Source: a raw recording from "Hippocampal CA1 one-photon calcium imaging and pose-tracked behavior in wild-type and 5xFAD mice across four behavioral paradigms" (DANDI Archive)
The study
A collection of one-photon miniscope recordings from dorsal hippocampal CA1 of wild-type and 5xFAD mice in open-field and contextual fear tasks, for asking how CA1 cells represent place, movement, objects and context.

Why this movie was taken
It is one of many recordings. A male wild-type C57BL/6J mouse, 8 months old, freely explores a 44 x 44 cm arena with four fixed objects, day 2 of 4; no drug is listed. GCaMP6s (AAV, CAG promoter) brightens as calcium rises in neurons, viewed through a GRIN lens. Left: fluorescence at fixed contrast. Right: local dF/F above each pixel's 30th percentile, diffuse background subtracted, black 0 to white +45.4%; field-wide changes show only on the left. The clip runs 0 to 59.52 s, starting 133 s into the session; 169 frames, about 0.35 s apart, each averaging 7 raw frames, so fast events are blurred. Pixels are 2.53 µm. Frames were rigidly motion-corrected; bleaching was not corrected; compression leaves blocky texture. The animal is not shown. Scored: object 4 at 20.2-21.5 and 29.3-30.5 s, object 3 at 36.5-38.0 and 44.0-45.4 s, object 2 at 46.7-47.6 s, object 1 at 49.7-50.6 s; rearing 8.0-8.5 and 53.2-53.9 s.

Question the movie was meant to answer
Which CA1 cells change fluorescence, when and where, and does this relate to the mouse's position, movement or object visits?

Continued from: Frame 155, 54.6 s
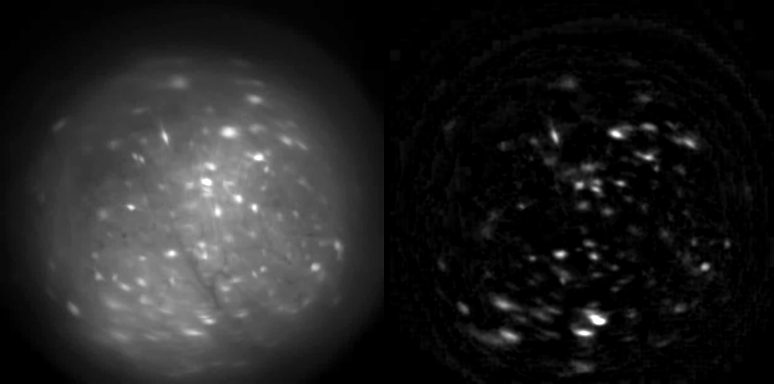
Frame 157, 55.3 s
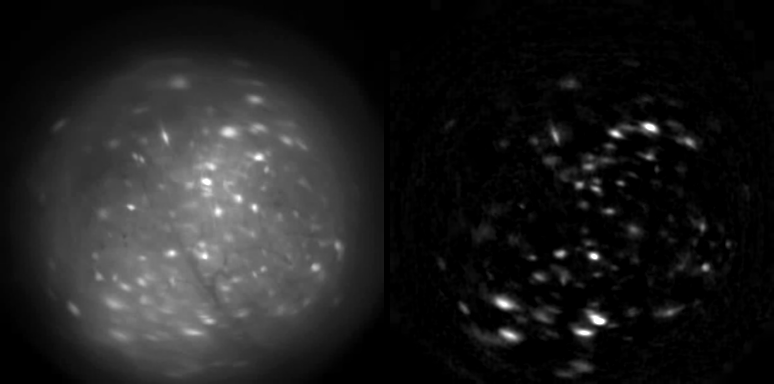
CA1 activity after the rearing (53.2-53.9 s) passes between neighbouring cells rather than ending together. On the far side of the centre, the neuron that brightened by 54.6 s dims slightly, while a neighbour climbs from 19 to 52% above baseline by 55.3 s. These opposing changes suggest separate firing, since a common focus or brightness change would tend to move both alike. The compact cell of the object 1 cluster, among the vessel branches, doubles over both samples and in raw fluorescence, consistent with a new burst as the mouse leaves the corner (54.6 s) for the arena centre (55.0 s). Its bursts at 24.1 and 51.0 s also came in the centre, so it is a candidate place cell. Across the trunk, the strongest trio member declines.

The vessel-base neuron is still very bright but falling, from 63 to 58%, while its marginal neighbour holds level. Elongated marginal sources keep strengthening a second and more after rearing ends, so their signal outlasts the posture. A faint streak is newly visible beyond the vessel's base. The vessel itself does not sharpen, so a focus change is a poor explanation for these rises.

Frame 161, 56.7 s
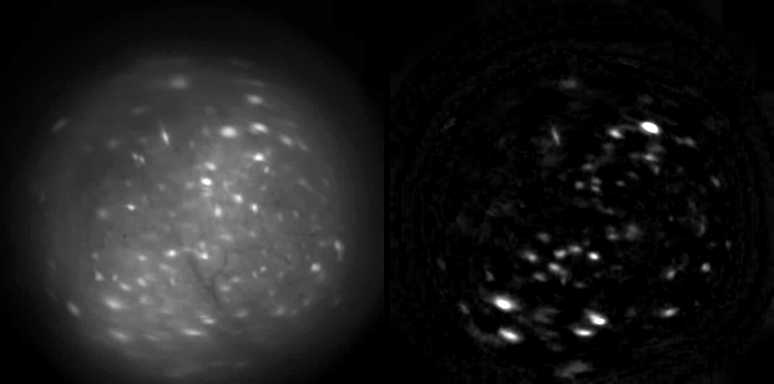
One neuron on the far side of the centre keeps gaining calcium while its neighbour decays. Already very bright at 55.3 s, it climbs from 52 to 80% above baseline by 56.0 s and to 100% by 56.7 s, in raw fluorescence too, nearly 3 s after rearing ended. The continued climb requires further bursts rather than slow GCaMP6s decay, and the divergence from its neighbour again supports separate firing. Most of the small central group weakens, as expected of calcium clearance.

Across the trunk, beside the strongest trio member, a diffuse patch brightens at 55.6 s and becomes a compact source by 56.0 s. Another source appears between that member and the compact cell near the branches, and a third brightens farther out; all persist. Shared input to neighbouring cells is possible, but their joint onset, the patch's changing shape and a fading of the vessel trunk over the same samples also fit a focus shift. The vessel-base neuron is clearing calcium, down from 58 to 52%, while the elongated marginal sources rise until about 56 s and then level off. No object visit or rearing is scored; the mouse is in the arena centre throughout, so place remains a possible drive for the far-side neuron.

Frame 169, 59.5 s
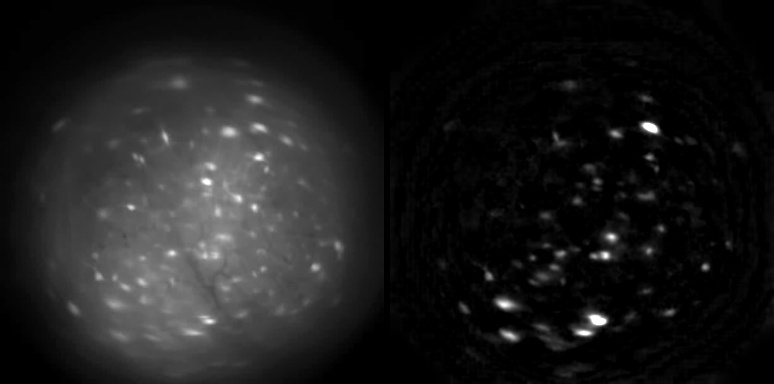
CA1 recruits a late group among the vessel branches as the clip ends, while earlier neighbours clear calcium. The compact cell there dims by 58.1 s; a source beside it is first faint at 58.5 s, then clear by 58.8 s and brighter still at 59.5 s. A second neuron, nearer the centre, emerges from a diffuse haze over the same second, and both also brighten in raw fluorescence. Opposite changes in adjoining cells favour separate firing over a common focus change, although the haze may be out-of-focus tissue. Shared input could explain the paired onset.

The vessel-base neuron fires again, climbing from 53 to 76% above baseline by 57.7 s and to 93% by 58.8 s. The neuron on the far side of the centre peaks near 57.4 s and eases slightly while still very bright, as slow clearance would produce. The row across the trunk fades, and the elongated marginal sources decline only slowly.

No object visit or rearing is scored as the mouse passes from the centre to a corner and wall. Across this minute the active ensemble turns over repeatedly. One neuron rose at both object 3 visits, but at different phases and again at object 1, and one marginal source rose with both rearings. Two occasions each, among so many cells, do not establish tuning.

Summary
CA1 neurons turn spike bursts into calcium influx, and GCaMP6s reports it with a slow decay: after a peak, signals here took typically 2-5 s to halve. Across this minute a sparse, changing subset of cells was active. The opening vessel-side group faded slowly while central cells rose at 4-7 s. Marginal and vessel-side sources followed around and after the first rearing (8-14 s), and central cells by 17-18 s. Activity thinned near the first object 4 visit, then one marginal neuron rose steeply from 23 s. At 31.5-32.2 s, separated cells fired together more tightly than chance alignment gives, as the mouse left a corner, then decayed at different rates. Vessel-side cells rose around the object 3 visits (36.8-37.6 and 43-44 s), and a branch-side cluster around object 1 (50-51.4 s). The vessel-base neuron fired in steps from 46 s (again at 47.5, 51.7-52.8 and 57.4-58.8 s), falling between them. Another wave came around and after the second rearing (53-57 s), with a neuron beyond the centre doubling its fluorescence. Renewed rises show repeated firing; plateaus alone do not, because decay is slow and the display saturates at 45%.

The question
Partly. The movie shows which cells changed and when; compact transients appear in raw fluorescence too, with tissue movement well under a cell width and no source following vessel sharpness beyond chance, so focus is not their main cause, though diffuse patches stay doubtful. Relation to behaviour is not established. New rises were no more frequent during object visits, or in the 1.5 s before them, than elsewhere, and onset rate did not follow the recorded 2-s speed. One neuron rose at both object 3 visits, at the start of the first and the end of the second, and again at object 1. One marginal source rose with both rearings, each in a corner. Single repeats like these have roughly a 1 in 10 chance of arising in some cell by coincidence. Objects 1 and 2 were visited once each, and no cell rose at both object 4 visits. Only coarse zone (centre, wall, corner) is recorded; the number of zone-preferring cells was no more than chance.

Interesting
1. The compact branch-side cell fired at 24, 48-51 and 55 s, with about 90% of its rise while the mouse was in the centre, where it spent a third of the time. It is the best place-cell candidate, though one among about a hundred tested. The vessel-base neuron shows the contrast: it fired with the pair at 31.9 s and again from 46 s, at the same spot, across wall, centre and corner. Test with demixed traces (CNMF-E) aligned to tracked position across the session.

2. The joint rise at 31.5-32.2 s came after object 4 contact, on leaving the corner, in a slow stretch (about 2 cm/s). Some of its members brightened separately at other times, so it is not a fixed group. A shared place or a ripple-like internal burst could explain it. Test with unaveraged frames and recorded field potentials for sharp-wave ripples.

3. Several of the brightest central somata in raw fluorescence show little dF/F. They may express more indicator, hold high resting calcium or fire steadily, which the percentile baseline would hide. The contrast is clear, the reason a guess. Test with two-photon imaging for nuclear filling, histology and targeted electrophysiology.

